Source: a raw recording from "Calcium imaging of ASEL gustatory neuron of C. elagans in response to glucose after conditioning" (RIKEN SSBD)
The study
Adult worms were fed overnight on NaCl-free plates with 100 mM glucose (conditioned) or none (naive), then imaged while glucose at the nose was stepped. Groups are naive wild type, conditioned wild type and conditioned unc-13(e51), a mutant defective in synaptic transmission.

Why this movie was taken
It is one of several naive wild-type (control) recordings, not chosen for what it shows. The head of one adult is held in a microfluidic device; ASEL expresses the FRET calcium indicator YC2.60. Three panels show the same field: CFP (left), YFP (middle), YFP/CFP ratio (right; blue 1.2 or less, lower calcium, to red 2.6 or more, higher calcium; brightness follows total fluorescence). 241 frames, about 0.544 s apart, 0 to about 131 s; 0.4 µm per pixel. Glucose starts at 15 mM, goes to 0 mM at about frame 101 (54 s) and back to 15 mM at about frame 201 (109 s); switch frames are inferred from the protocol. Background-subtracted and smoothed; no motion, bleaching or bleed-through correction. Movement and focus change brightness; colour at dim edges or in autofluorescent tissue is not a calcium readout.

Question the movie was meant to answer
Does the ASEL calcium signal in a naive worm change when glucose is removed or returned, and if so, when and in which direction?

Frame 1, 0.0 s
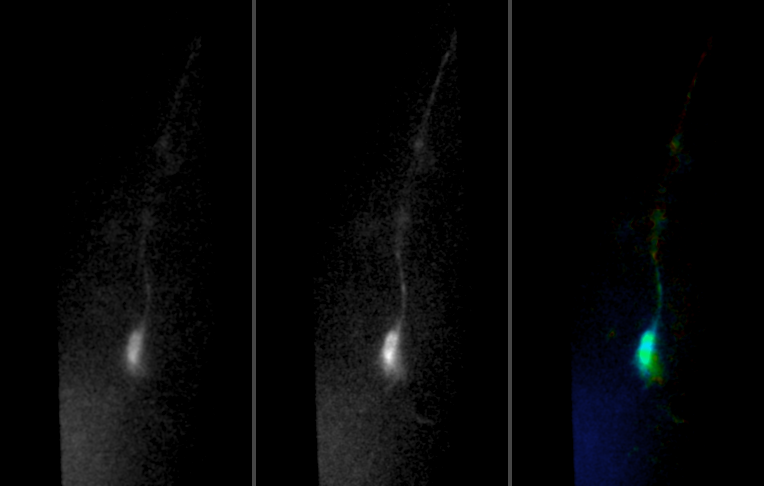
ASEL, the left member of the ASE pair of taste neurons, samples the fluid at the worm's nose and reports it as calcium. Its cell body lies well behind the nose and sends a single dendrite forward, which can be followed here in YFP until it leaves the imaged field; the nose tip and the sensory cilium are not shown. From other work, ASEL is an ON cell for salt: a rise in NaCl lets calcium in through TAX-2/TAX-4 cGMP-gated channels in the cilium, the cell depolarizes, and EGL-19 calcium channels carry the signal down the dendrite (PMC6401061). How it handles glucose is the question here. Calcium binding to YC2.60 increases energy transfer from CFP to YFP, so a true rise should lift the ratio with YFP up and CFP down.

The neuron now sits in 15 mM glucose, with no step yet. Its cell body has a low-to-middle ratio, near 1.7 on the 1.2 to 2.6 scale, consistent with modest resting calcium, though one frame cannot show that it is steady. The higher ratios along the distal dendrite and rear edge of the soma come from weak signal, and the low-ratio tissue behind is probably autofluorescent, so the bright soma is the readout to follow. If ASEL treats glucose like salt, removal should lower or spare calcium and return should raise it; an opposite response would argue against that.

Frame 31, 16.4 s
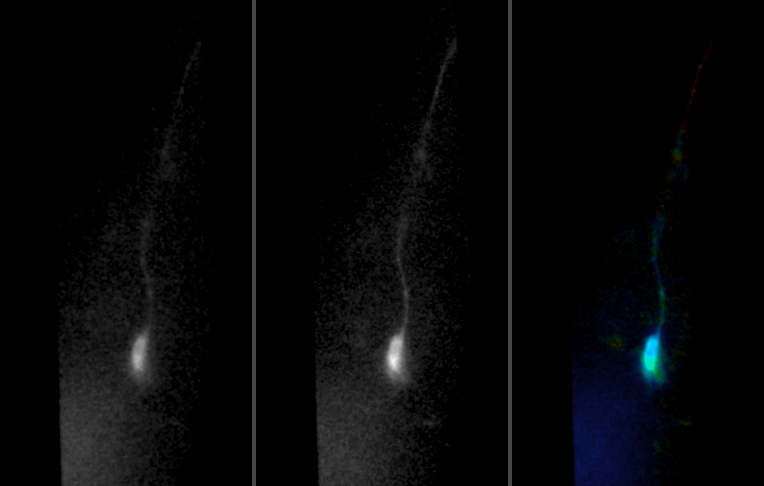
ASEL lowers its resting calcium while the glucose at its nose stays at 15 mM, so this drift is not a response to a step. The soma ratio is near 1.7 at first, edges up to about 1.75 near 5 s, falls to about 1.52 by 11 to 13 s, and then stays near that lower level through 16 s, perhaps recovering a little. The proximal dendrite falls with it. A fall over several seconds fits calcium pumps and exchangers clearing calcium a little faster than it enters, probably as the neuron settles after the excitation light came on or after handling, or as a spontaneous fluctuation.

YFP dims by nearly a tenth while CFP brightens, the opposite change expected of falling calcium, and the soma hardly moves during most of the fall. The brief early rise also argues against steady YFP bleaching as the whole explanation. The resting level therefore wanders by itself, and a glucose response must exceed this drift and follow the switch.

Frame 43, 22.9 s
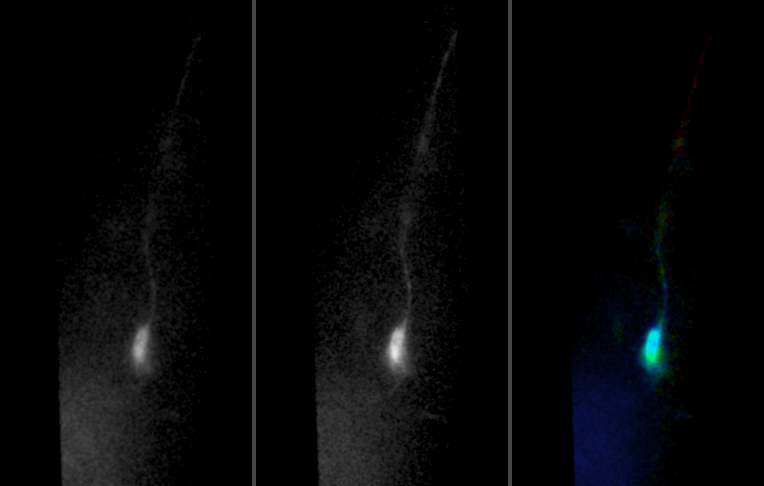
ASEL produces a small, brief calcium rise and then recovers, all in unchanged 15 mM glucose, so this is spontaneous activity or a movement effect rather than a response to a step. The soma ratio climbs from about 17.5 s, peaks at about 1.8 near 19.6 s, and falls over the next 1 to 3 s to near its starting level of about 1.6. The proximal dendrite tends the same way, though it is dim.

The likely cause is a short depolarization that opens voltage-gated calcium channels, after which pumps and exchangers clear the calcium. Channel noise, input from other neurons or pressure on the nose could trigger it, and none can be singled out here. At the peak the soma dims by about a tenth in CFP while YFP holds up, and the tissue behind keeps its low ratio, which favours real calcium over an illumination change. The head rocks a few micrometres forward and back meanwhile, so focus may contribute. A glucose response must therefore be larger or longer than this few-second fluctuation.

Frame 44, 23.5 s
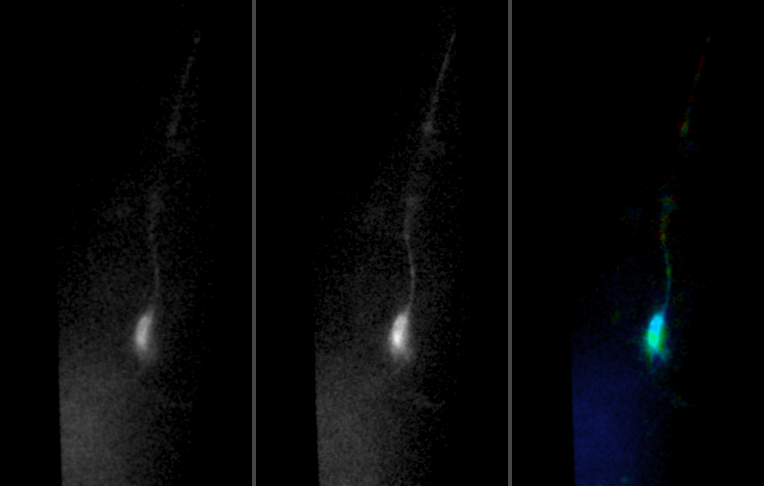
The worm pushes its head forward in the channel, and ASEL rides along without a clear calcium change. Over about half a second the soma, the proximal dendrite and the autofluorescent tissue behind all shift about 5 to 6 µm toward the nose, and a swelling on the distal dendrite advances by about the same amount, so this part of the head slides nearly as one block rather than being squeezed against a fixed nose. Body-wall muscle probably does this; the dendrite's visible end stays put only because the imaged field ends there.

The soma's core stays at the low-to-middle ratio it had after the earlier rise. The somewhat higher ratio toward its rear and along its ragged margins appears with the movement, and CFP and YFP barely change, so blur or imperfect overlap of the channels is a likelier cause than calcium entry. Glucose is still 15 mM, so this is not a step response. A shift this large leaves the core ratio unchanged, which makes movement a weaker explanation for the 19.6 s rise, although it can alter the ratio's pattern at the soma's edges.

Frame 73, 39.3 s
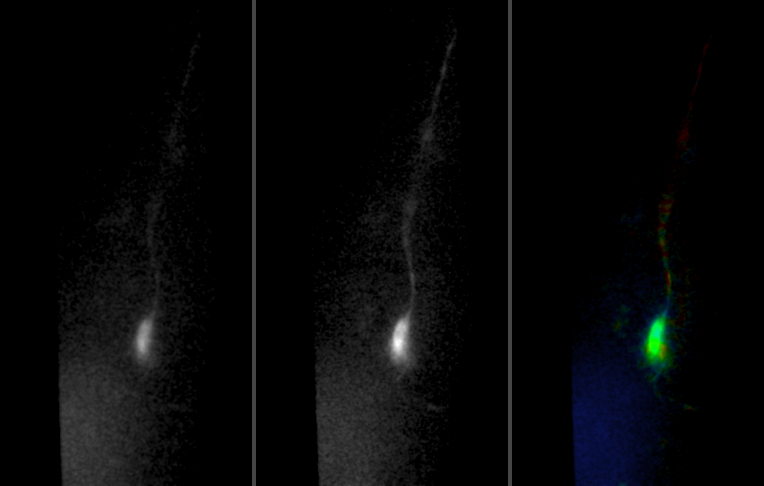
ASEL raises its calcium again while the glucose at its nose is still 15 mM, so this too is spontaneous rather than a response to removal. A first small rise peaks near 28 s and is back near its starting level by about 31 s. The soma ratio then steps up within about a second near 34 s, from about 1.67 to 1.82, and creeps on to about 1.88, the middle of the scale, by 39.3 s, where it is raised through the bright core of the soma, not only at the margins. No recovery is visible yet.

The soma is dimmer in CFP than at 23.5 s while YFP is brighter, the autofluorescent tissue keeps its low ratio, and the step comes while the head is nearly still, all of which favour calcium entry over an illumination or movement change. The proximal dendrite rises too. The head slides slightly back only afterwards. A quick step followed by a raised level probably reflects a sustained weak depolarization, with calcium entry soon balanced by pumping, from intrinsic fluctuation or input from other neurons. If this lasts until 54 s, the baseline for glucose removal will be raised, and a fall then could be spontaneous recovery.

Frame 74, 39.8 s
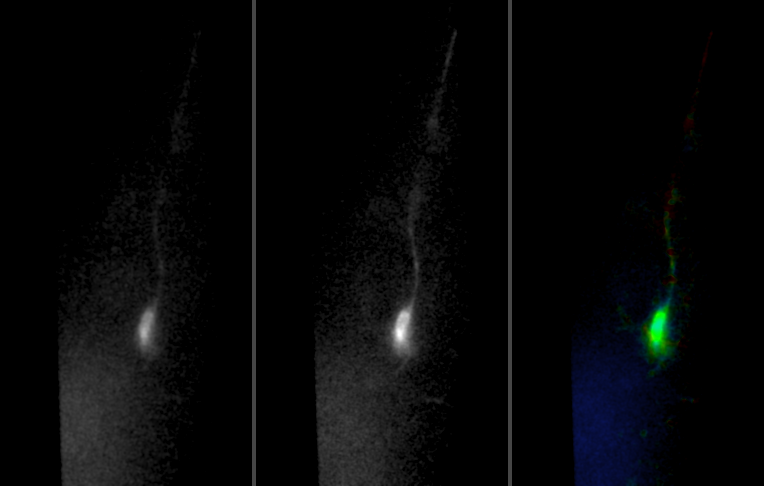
The worm pushes its head forward again, and ASEL is carried with it while its raised calcium holds. Within about half a second the soma, the proximal dendrite and the thin process behind the soma all shift toward the nose by about 3 to 4 µm, a swelling on the distal dendrite advances at least as far, and the mid-dendrite fades. As at 23.5 s, this fits body-wall muscle sliding the head along the channel, probably with some tilt out of focus.

The soma's bright core keeps about the same mid-scale ratio, with no clear opposite change in CFP and YFP, so neither recovery nor further calcium entry is evident. The higher-ratio patch at the soma's rear edge shrinks while the opposite margin gains a little. Such a switch during movement points to imperfect channel overlap rather than local calcium. The core's persistence through the shift supports the rise being real. Glucose is still 15 mM.

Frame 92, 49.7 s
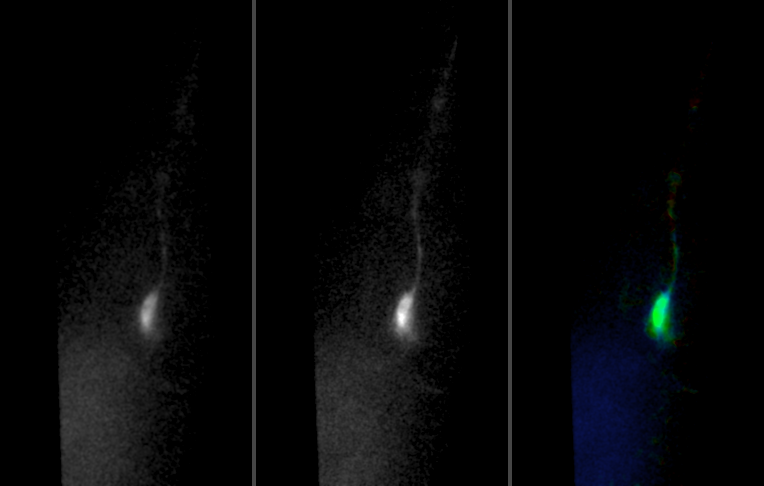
ASEL clears most of the calcium from its spontaneous rise while the glucose at its nose is still 15 mM, then takes a little back. The soma's core ratio begins to fall from about 1.87 at 42 s and reaches about 1.7 by 48 s. YFP dims while CFP holds or brightens slightly, and the soma barely moves during this fall, so displacement is a poor explanation and a real decline is likely. Probably the depolarization has ended, so channels admit less calcium while pumps and exchangers keep removing it.

Between 48.0 and 49.7 s the core ratio climbs back to about 1.8, a rebound of more than half of what had been lost. Most of it is present by 49.1 s, before the main forward push of the head, in which the soma advances about 4 µm, the distal dendrite moves with it and much of the dendrite dims. The rise is therefore probably slight calcium entry rather than movement alone. ASEL's baseline is not yet settled as glucose removal nears, and rises and falls over several seconds clearly occur without any step.

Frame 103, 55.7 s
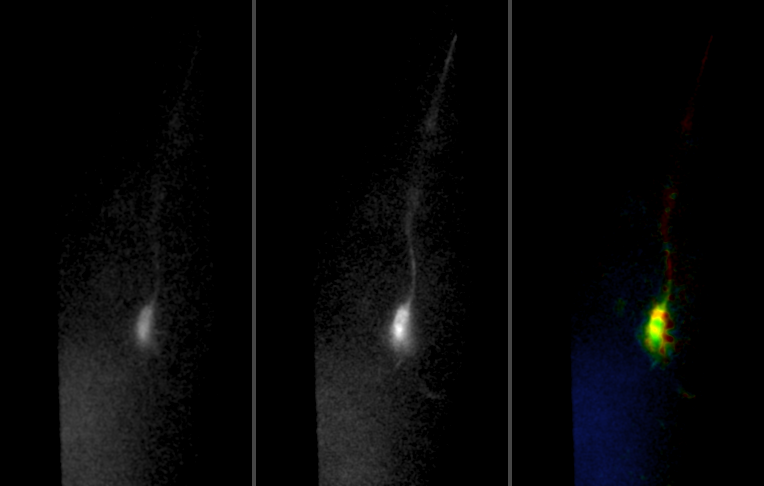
ASEL fires a rapid, strong calcium rise just after glucose is removed, the opposite direction to the one predicted if it treated glucose like salt. The soma finishes its spontaneous decline by about 52 s and stays low, near 1.6, through 54.6 s, just past the nominal switch. By 55.1 s its core has risen to about 1.9 and by 55.7 s to about 2.2, faster and higher than any earlier rise.

The dendrite rises too, and appears to lead: at 55.1 s the proximal dendrite has already covered well over half of its rise, the soma only about a quarter. That order fits a signal spreading from the sensory ending toward the cell body, as salt-evoked depolarization does through EGL-19 channels in ASEL (PMC6401061), though a thin process also fills faster and its signal is noisy. In both compartments CFP falls as YFP strengthens and the autofluorescent tissue stays low, so calcium entry is the best reading. The head draws back slightly, so the highest ratios along one soma margin are probably imperfect channel overlap.

Loss of glucose could act on ASEL directly or through other neurons, and a flow or pressure change at the switch remains possible. Spontaneous coincidence is unlikely, given the size and timing.

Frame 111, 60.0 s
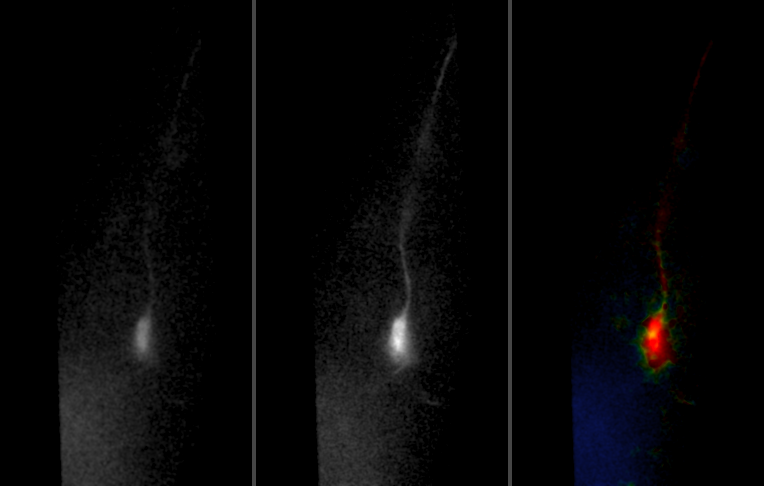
ASEL drives its calcium to the top of the display range within about 3 s of glucose removal and holds it there. The soma core climbs through 56.2 s, is mostly at the top by 57.3 s and is highest, at a ratio near 2.7, from about 57.9 to 59.5 s. It is still about 2.6 at 60.0 s, where a small lower patch appears, too slight to call recovery. Soma CFP drops by about a third while YFP strengthens and then eases, and the autofluorescent tissue keeps its low ratio, so calcium entry remains the best reading.

The rise, about 1.1 ratio units, is roughly three times the whole range of the earlier spontaneous wandering, strengthening the link to glucose removal. Calcium channels probably remain open, with entry balancing clearance. YFP and CFP put the peak only just above the display limit, but high-affinity YC2.60 could still compress changes there.

The worm draws its head back steadily during the rise, a retreat already under way before glucose was removed, so the rise did not start it. Movement also does not explain the rise, because similar shifts earlier left the core ratio nearly unchanged.

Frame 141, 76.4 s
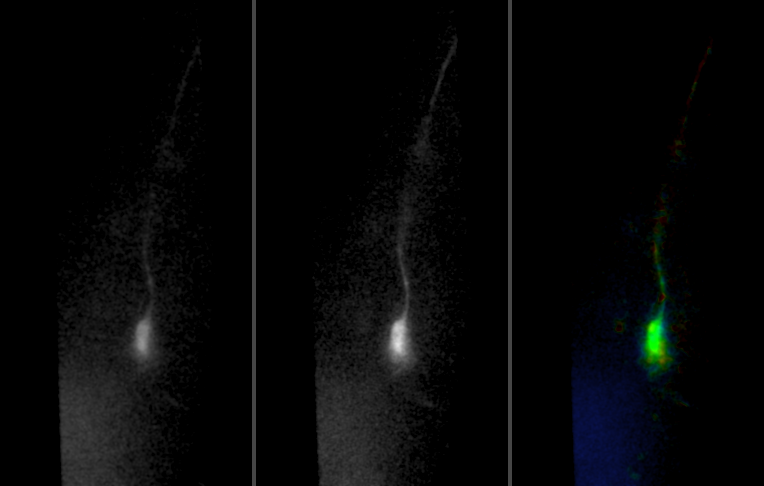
ASEL brings its calcium down from the peak although glucose is still absent, so its response to removal is largely a transient that adapts rather than a signal held in full for as long as glucose is gone. The soma core eases from 60 s, is clearly below the top of the display range by about 63 s, loses rather more than half of the excess by about 68 s, barely changes to 71.0 s, then eases to mid-scale, near 1.9, by 76.4 s. This is still well above the level of 1.6 just before the switch, with about a quarter of the rise remaining, so recovery is incomplete.

The proximal dendrite falls too, and its CFP becomes easier to see. Soma YFP dims while CFP brightens, with little movement, and the early, steep fall is unlike steady bleaching, so this is probably a real calcium decline. Channel inactivation or waning sensory drive probably reduces entry while pumps and exchangers continue clearance. Adaptation within ASEL and fading input from other neurons cannot be separated here. Slow release of calcium from high-affinity YC2.60 may prolong the apparent tail.

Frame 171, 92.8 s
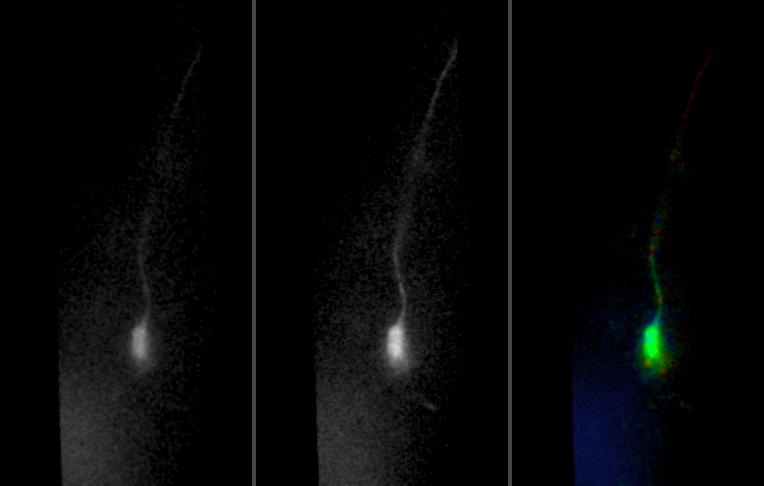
ASEL settles to a raised, fairly steady calcium level while glucose remains absent, with most of the removal response gone and no second large rise. The soma core eases slightly by 79.1 s, then stays near the middle of the scale, averaging about 1.86. It swings modestly up near 90 s and again near 92 s, easing to about 1.87 at 92.8 s; these swings are no larger than the spontaneous wandering seen before the switch. Between about 87 and 90 s the soma brightens in CFP and YFP together as the head shifts slightly, as a focus change would produce. The proximal dendrite shows no clear trend.

Calcium entry and clearance are probably close to balance again, but at a higher set point: the soma stays about 0.25 above its level just before removal, level with the highest spontaneous values in 15 mM glucose. YFP bleaching would lower the ratio, so it does not explain this offset, and a lasting drive in the absence of glucose is probable, though the baseline wandered before. ASEL thus seems to signal the drop in glucose most strongly and its continued absence more weakly, and this gives a usable baseline for glucose return at about 109 s.

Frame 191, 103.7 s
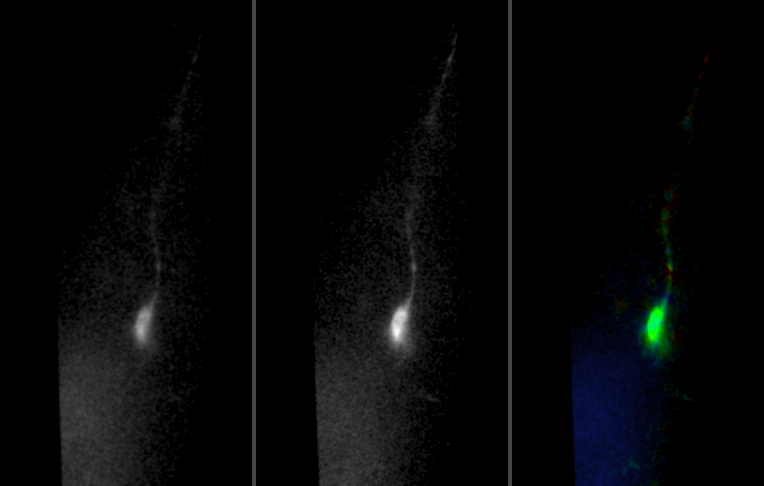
ASEL holds its calcium near the raised, mid-scale level through this stretch of the glucose-free period, so its response to removal has neither restarted nor fully ended. The soma's core ratio averages about 1.87, flickers by small amounts and rises briefly to about 2.0 near 102.6 s, but shows nothing like the rise after 54 s. Entry and clearance are probably close to balanced, with some residual drive still keeping calcium above its level before removal.

Between 102.1 and 103.7 s the worm pushes its head forward again. The soma moves about 6 µm toward the nose with the proximal dendrite, while the thin process behind it moves less, and the soma tilts and much of the dendrite dims, so the head tissue bends or compresses as it moves. This resembles the earlier thrusts and probably reflects body-wall muscle working in the channel. The soma becomes sharper and brighter in both CFP and YFP, as a focus change would produce, and its core ratio returns to its plateau. Glucose is still absent, so the thrust is not a reaction to its return, but the new position could complicate the reading at about 109 s.

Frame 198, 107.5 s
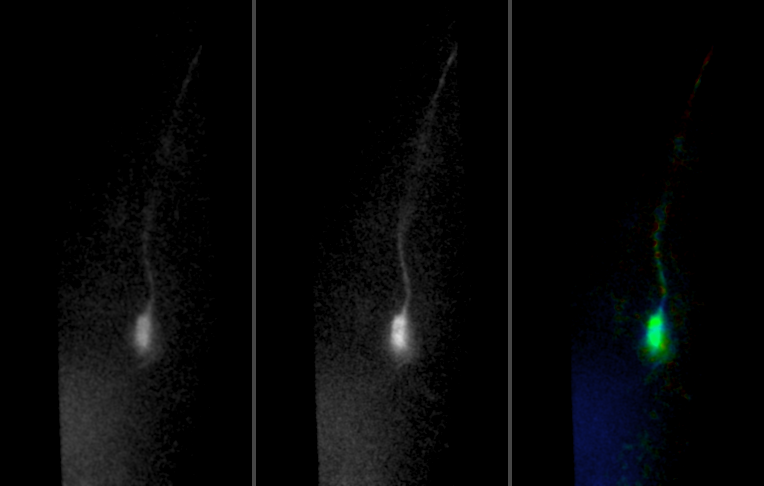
ASEL lets its calcium slip slightly lower and then partly recover while glucose is still absent, so this small dip comes before the nominal return at about 109 s and should not be credited to it. The soma's core ratio eases from about 1.88 at 104.2 s, is lowest at about 1.75 near 105.9 to 106.4 s, and is back near 1.8 by 107.5 s. Clearance probably exceeds entry briefly, most likely as more of the spontaneous wandering seen earlier. CFP and YFP show no clear opposite change, so focus could also contribute.

The worm then relaxes from its forward thrust. The soma drifts back about 4 to 5 µm, mostly after 106.4 s, and turns more upright, while the proximal dendrite bows. The ratio fell before most of this retreat, so backward movement alone does not explain it. ASEL therefore approaches glucose return from near mid-scale, still above its level before removal, so either a rise or a fall could be seen.

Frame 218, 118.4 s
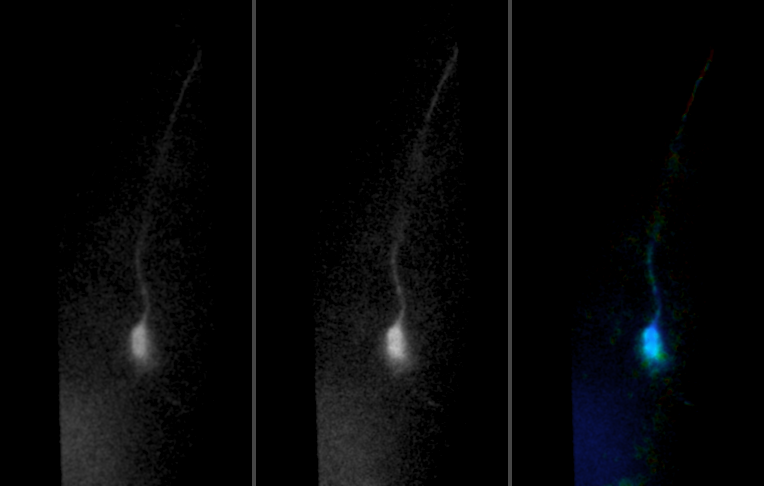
ASEL lowers its calcium when glucose returns, the opposite direction to its rise on removal. The soma's core ratio is back up near mid-scale, about 1.8, at 109.2 s, so the earlier dip had ended. It begins to fall about a second after the nominal switch, is near 1.66 at 111.3 s, falls further through 113.0 to 114.6 s, to about 1.5, and stays low to 118.4 s.

The proximal dendrite falls too. In the soma CFP brightens by about a tenth in the first 3 s while YFP holds and the head stays almost still, and by 118.4 s YFP is well below its starting brightness while CFP remains above its own, which favours a real calcium decline. Small forward and backward shifts come after most of the drop, so movement is a poor explanation.

Glucose probably reduces a tonic depolarizing drive, letting pumps and exchangers outpace calcium entry. It could act on ASEL directly or through other neurons, and a flow or osmotic effect remains possible. The paired opposite responses suggest that naive ASEL behaves as an OFF cell for glucose, unlike its ON response to salt. The fall, about 0.3, is no larger than the total range of the earlier wandering, so its timing and persistence carry the case, and this is one worm.

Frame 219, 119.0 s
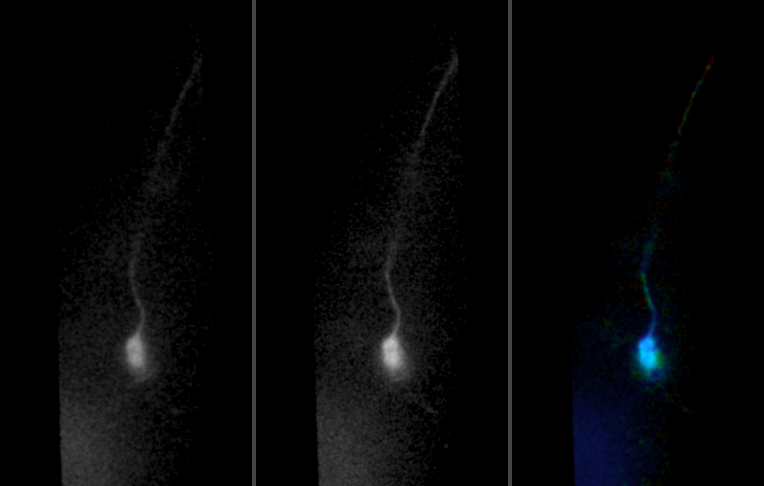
The worm draws its head tissue back in the channel, and ASEL is carried with it while its calcium stays at the low level reached after glucose returned. Within about half a second the soma and proximal dendrite shift about 4 µm away from the nose and slightly sideways. The proximal dendrite bends more sharply, so the tissue around it is deforming rather than sliding as one block. Body-wall muscle probably does this, as in the earlier thrusts but in the opposite direction.

The soma's bright core keeps its low ratio, with no clear opposite change in CFP and YFP, so calcium entry and clearance have probably not shifted. The bent stretch of dendrite and one soma margin gain a patchy higher ratio, which points to imperfect channel overlap during movement rather than local calcium entry. That the core stays low through this retraction modestly supports the fall after glucose return being real, and glucose is still 15 mM, so no new step explains the movement.

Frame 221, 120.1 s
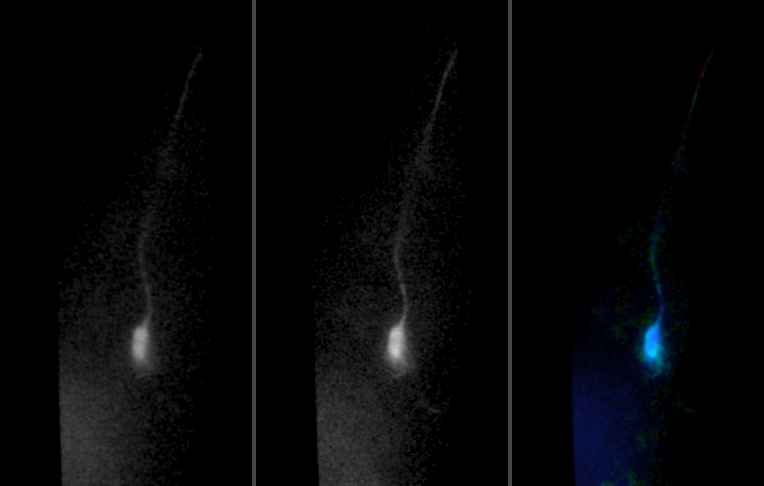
The worm reverses its retraction and carries ASEL back toward the nose, while the neuron keeps its calcium low about 11 s after glucose returned. The soma barely moves at first, then advances and shifts sideways, mostly after 119.5 s, covering about 3 µm in all. The proximal dendrite's sharp bend opens into a gentler curve. Relaxation or reversal of the body-wall muscle contraction would probably do this, with the bent dendrite straightening as the surrounding tissue recovers its shape.

The soma's core ratio stays low, perhaps slightly lower at its front, but a change this small during movement cannot be credited to calcium. The patchy higher ratio along the bent dendrite and one soma margin largely fades, which supports the earlier view that it was a movement effect rather than local calcium entry. The core has now stayed low through movement in both directions, so head position is unlikely to explain the fall after glucose return.

